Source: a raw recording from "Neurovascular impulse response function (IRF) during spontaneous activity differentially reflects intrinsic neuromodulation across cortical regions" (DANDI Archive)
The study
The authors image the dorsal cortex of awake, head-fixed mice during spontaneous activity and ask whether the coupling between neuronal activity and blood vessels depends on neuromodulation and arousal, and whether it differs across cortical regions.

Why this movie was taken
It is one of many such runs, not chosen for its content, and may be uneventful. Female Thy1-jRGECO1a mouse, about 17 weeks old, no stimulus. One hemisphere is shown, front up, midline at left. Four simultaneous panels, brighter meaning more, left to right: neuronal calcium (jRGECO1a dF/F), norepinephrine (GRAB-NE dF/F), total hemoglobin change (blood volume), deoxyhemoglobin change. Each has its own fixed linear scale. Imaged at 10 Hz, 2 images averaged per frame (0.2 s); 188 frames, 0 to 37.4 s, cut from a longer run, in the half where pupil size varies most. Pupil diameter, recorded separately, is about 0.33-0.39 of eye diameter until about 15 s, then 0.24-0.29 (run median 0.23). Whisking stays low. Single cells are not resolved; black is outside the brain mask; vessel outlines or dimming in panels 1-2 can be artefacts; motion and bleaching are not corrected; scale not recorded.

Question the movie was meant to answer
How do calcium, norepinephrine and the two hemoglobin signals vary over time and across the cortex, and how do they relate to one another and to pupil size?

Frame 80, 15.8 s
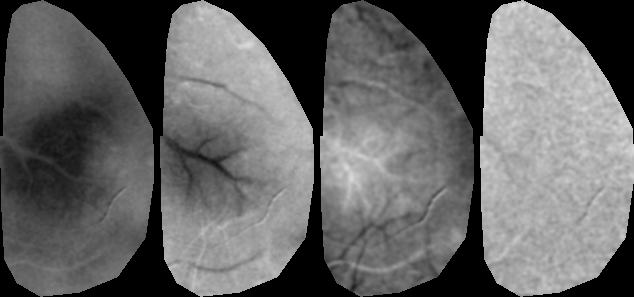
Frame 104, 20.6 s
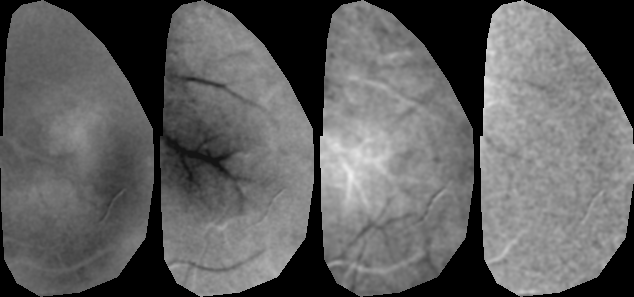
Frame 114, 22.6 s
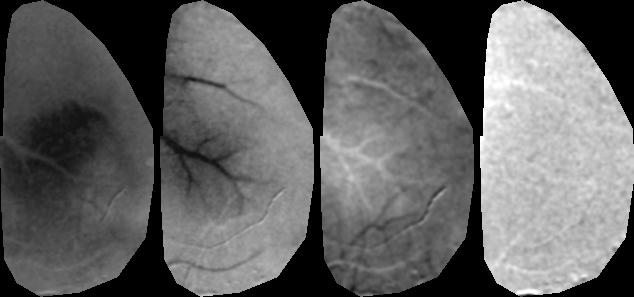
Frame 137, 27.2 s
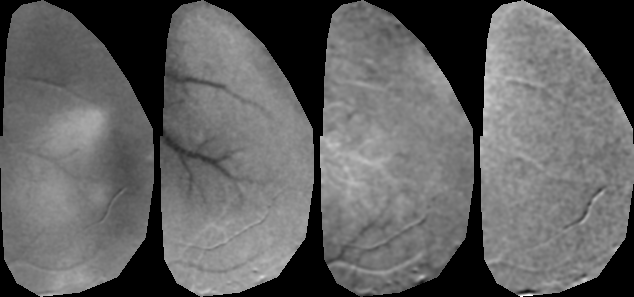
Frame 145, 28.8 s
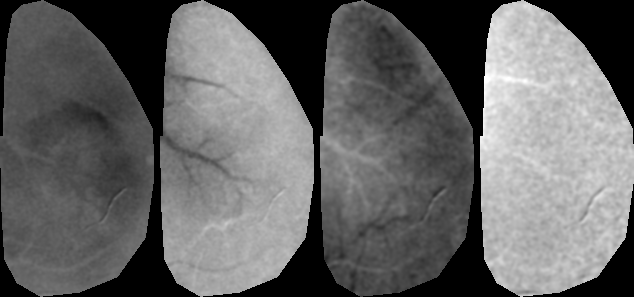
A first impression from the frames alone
The front rim of the central domain stays silent after its interior has recovered. Seen: at 25.6 and 28.8 s the interior and posteromedial part have recovered, but a narrow dark crescent remains along the sharp front edge. At 37.0 s a dark arc again follows the front-lateral border. At 27.2 s the burst ends at a similar sharp front-lateral corner, so bursts and silences seem to share one boundary. Inference: the border cells may recover last because they receive less recurrent or thalamic drive, or because neighbouring active cortex inhibits them. A fixed edge for both rise and fall suggests an anatomical module rather than a freely spreading wave. The notes describe the edge but not the lagging rim.

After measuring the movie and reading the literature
Front rim sometimes darker than both neighbours
In one 37-second recording, the front strip of a quiet patch of mouse cortex was at times darker than the tissue on both sides, but it recovered clearly later than the interior in only 1 of 6 measured recoveries, and this did not repeat as a rule in other recordings.

The claim that the front rim stays silent after its interior has recovered fails as a rule. The rim was later by more than one frame in 1 of 6 measured recoveries, and 0 of 2 other movies measured show it consistently. Area registration and laminar recording, which the anatomical claim needs, could not be done.

A dark crescent is nevertheless there. In this run the rim of a patch that is probably limb somatosensory cortex (position only) was 1.4-2.0% below both neighbours at frames 129-130, 145 and 186, against noise near 0.4%, and more than 0.5% below both in 51 of 188 frames. It does not follow vessels (r 0.00-0.24). Yet the interior was only partly recovered at 129 and 145, and still deeply quiet at 186.

In the one late recovery, rim and interior began to rise together; the rim rose less at first, so its half-height fell in the second step 0.6 s later. Some measurements favour the reader: the small timing differences point to a later rim in 5 of 6 recoveries, and after frame 112 the rim spent 52 frames below -4.5% against 32 for the interior. Others do not: earlier (66-111) it was 15 against 20, at 83-99 the rim was brighter by 0.7%, 5 of 5 falls coincided, and 8 of 10 upstrokes in the reader's range had zero lag.

The edge holds in 10 of 10 later quiet windows but only 2 of 4 bursts, so bursts and silences do not simply share one boundary.

Interior plus front cortex explain 95% of the rim signal with weights summing above one. A strip that follows both sides with slightly larger swings looks darkest when both are low: this accounts for frame 186, most of 145 and part of 129. The fit is in-sample, and movie 022 goes against simple scaling. Two discrete territories remain possible. No cause was tested.

Could processing make it? Averaging two images limits timing to 0.2 s. One-pixel smoothing cannot make a rim darker than both sides, but uneven baseline fluorescence, scatter or residual blood signal could change its gain or level; haemoglobin explains 21% of the rim-interior difference over 66-188 and 1% after 112. The clip is 37 s of a longer run, too short to settle averages.

The nearest paper opened, PMC4686423, shows induced, regionally restricted OFF periods in mouse S1, without a rim. The source paper was not found. What is left as new is a thin, intermittently darker strip in one run.

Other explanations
(a) Two discrete territories, front-lateral and medial-posterior (about 25%). For: seed maps and the half-recovery step 20-25 px inside the edge. Against/limits: a smooth correlation gradient would look similar; the sharp map step comes partly from the half-height threshold. My earlier idea that weak upstrokes recruit one territory and strong bursts both is not supported: the largest burst (153) has a smaller rim rise (6.55 vs 7.95) and the modest 104 a larger one (3.73 vs 3.37).
(b) Slow baseline or haemodynamic offset (about 15%). For: haemoglobin differences explain 21% of rim-interior variance over 66-188. Against: 1% over 112-188; HbT difference -0.34 to -0.37 uM across 126-129.
(c) Border cells recover last through weaker drive (about 8%). For: event 129, sign in 5 of 6. Against: size in 5 of 6, rim above interior at 83-99, no repeat.
(d) Inhibition by active neighbours (about 5%). For: lateral field active near 125. Against: the front strip has positive weight, 0.47-0.69; the lateral field was not tested as a predictor.
(e) Vessel outline (about 2%): a check.

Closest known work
Nearest opened: PMC4686423 (by keyword): thalamic reticular activation gives spatially restricted slow waves with OFF periods in S1 of awake mice. Same: regional silence. Differs: induced, LFP, no edge or rim.
PMC10097678 (by keyword): adjacent forelimb, hindlimb and motor territories, a possible transition zone and a boundary that varies between animals. Differs: evoked, no silences.
PMC9722264 (by keyword): persistent and slow-wave states with silent periods in mouse calcium imaging. Differs: slow-wave state under isoflurane, no rim.
PMC6596702 and PMC3928052 could not be opened. PMC12632314 abstract only.
Left as new: only that a thin front strip was at times darker than both neighbours in one awake run.

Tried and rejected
The first registration of 022 ran off the image and was discarded. The ring-sector measure failed to show the crescent at 140-151 (+0.34) and 154-170 (+0.69); front-lateral minus core was negative at 127-136 (-0.2), 184-187 (-0.4) and 1-65 (-1.61). It uses a smoothed threshold contour, but it counts against a robust rim. The crescent-map correlation near 0.9 between events partly reflects the shared edge step (0.62 at 78-82) and is not used. Withdrawn from my first report: that the rim led in 018 (zero lag), that its bright count was 60 (59), and the weak/strong burst rule. Not run: held-out fit, lateral field as predictor, area-map registration, full runs, laminar recording.

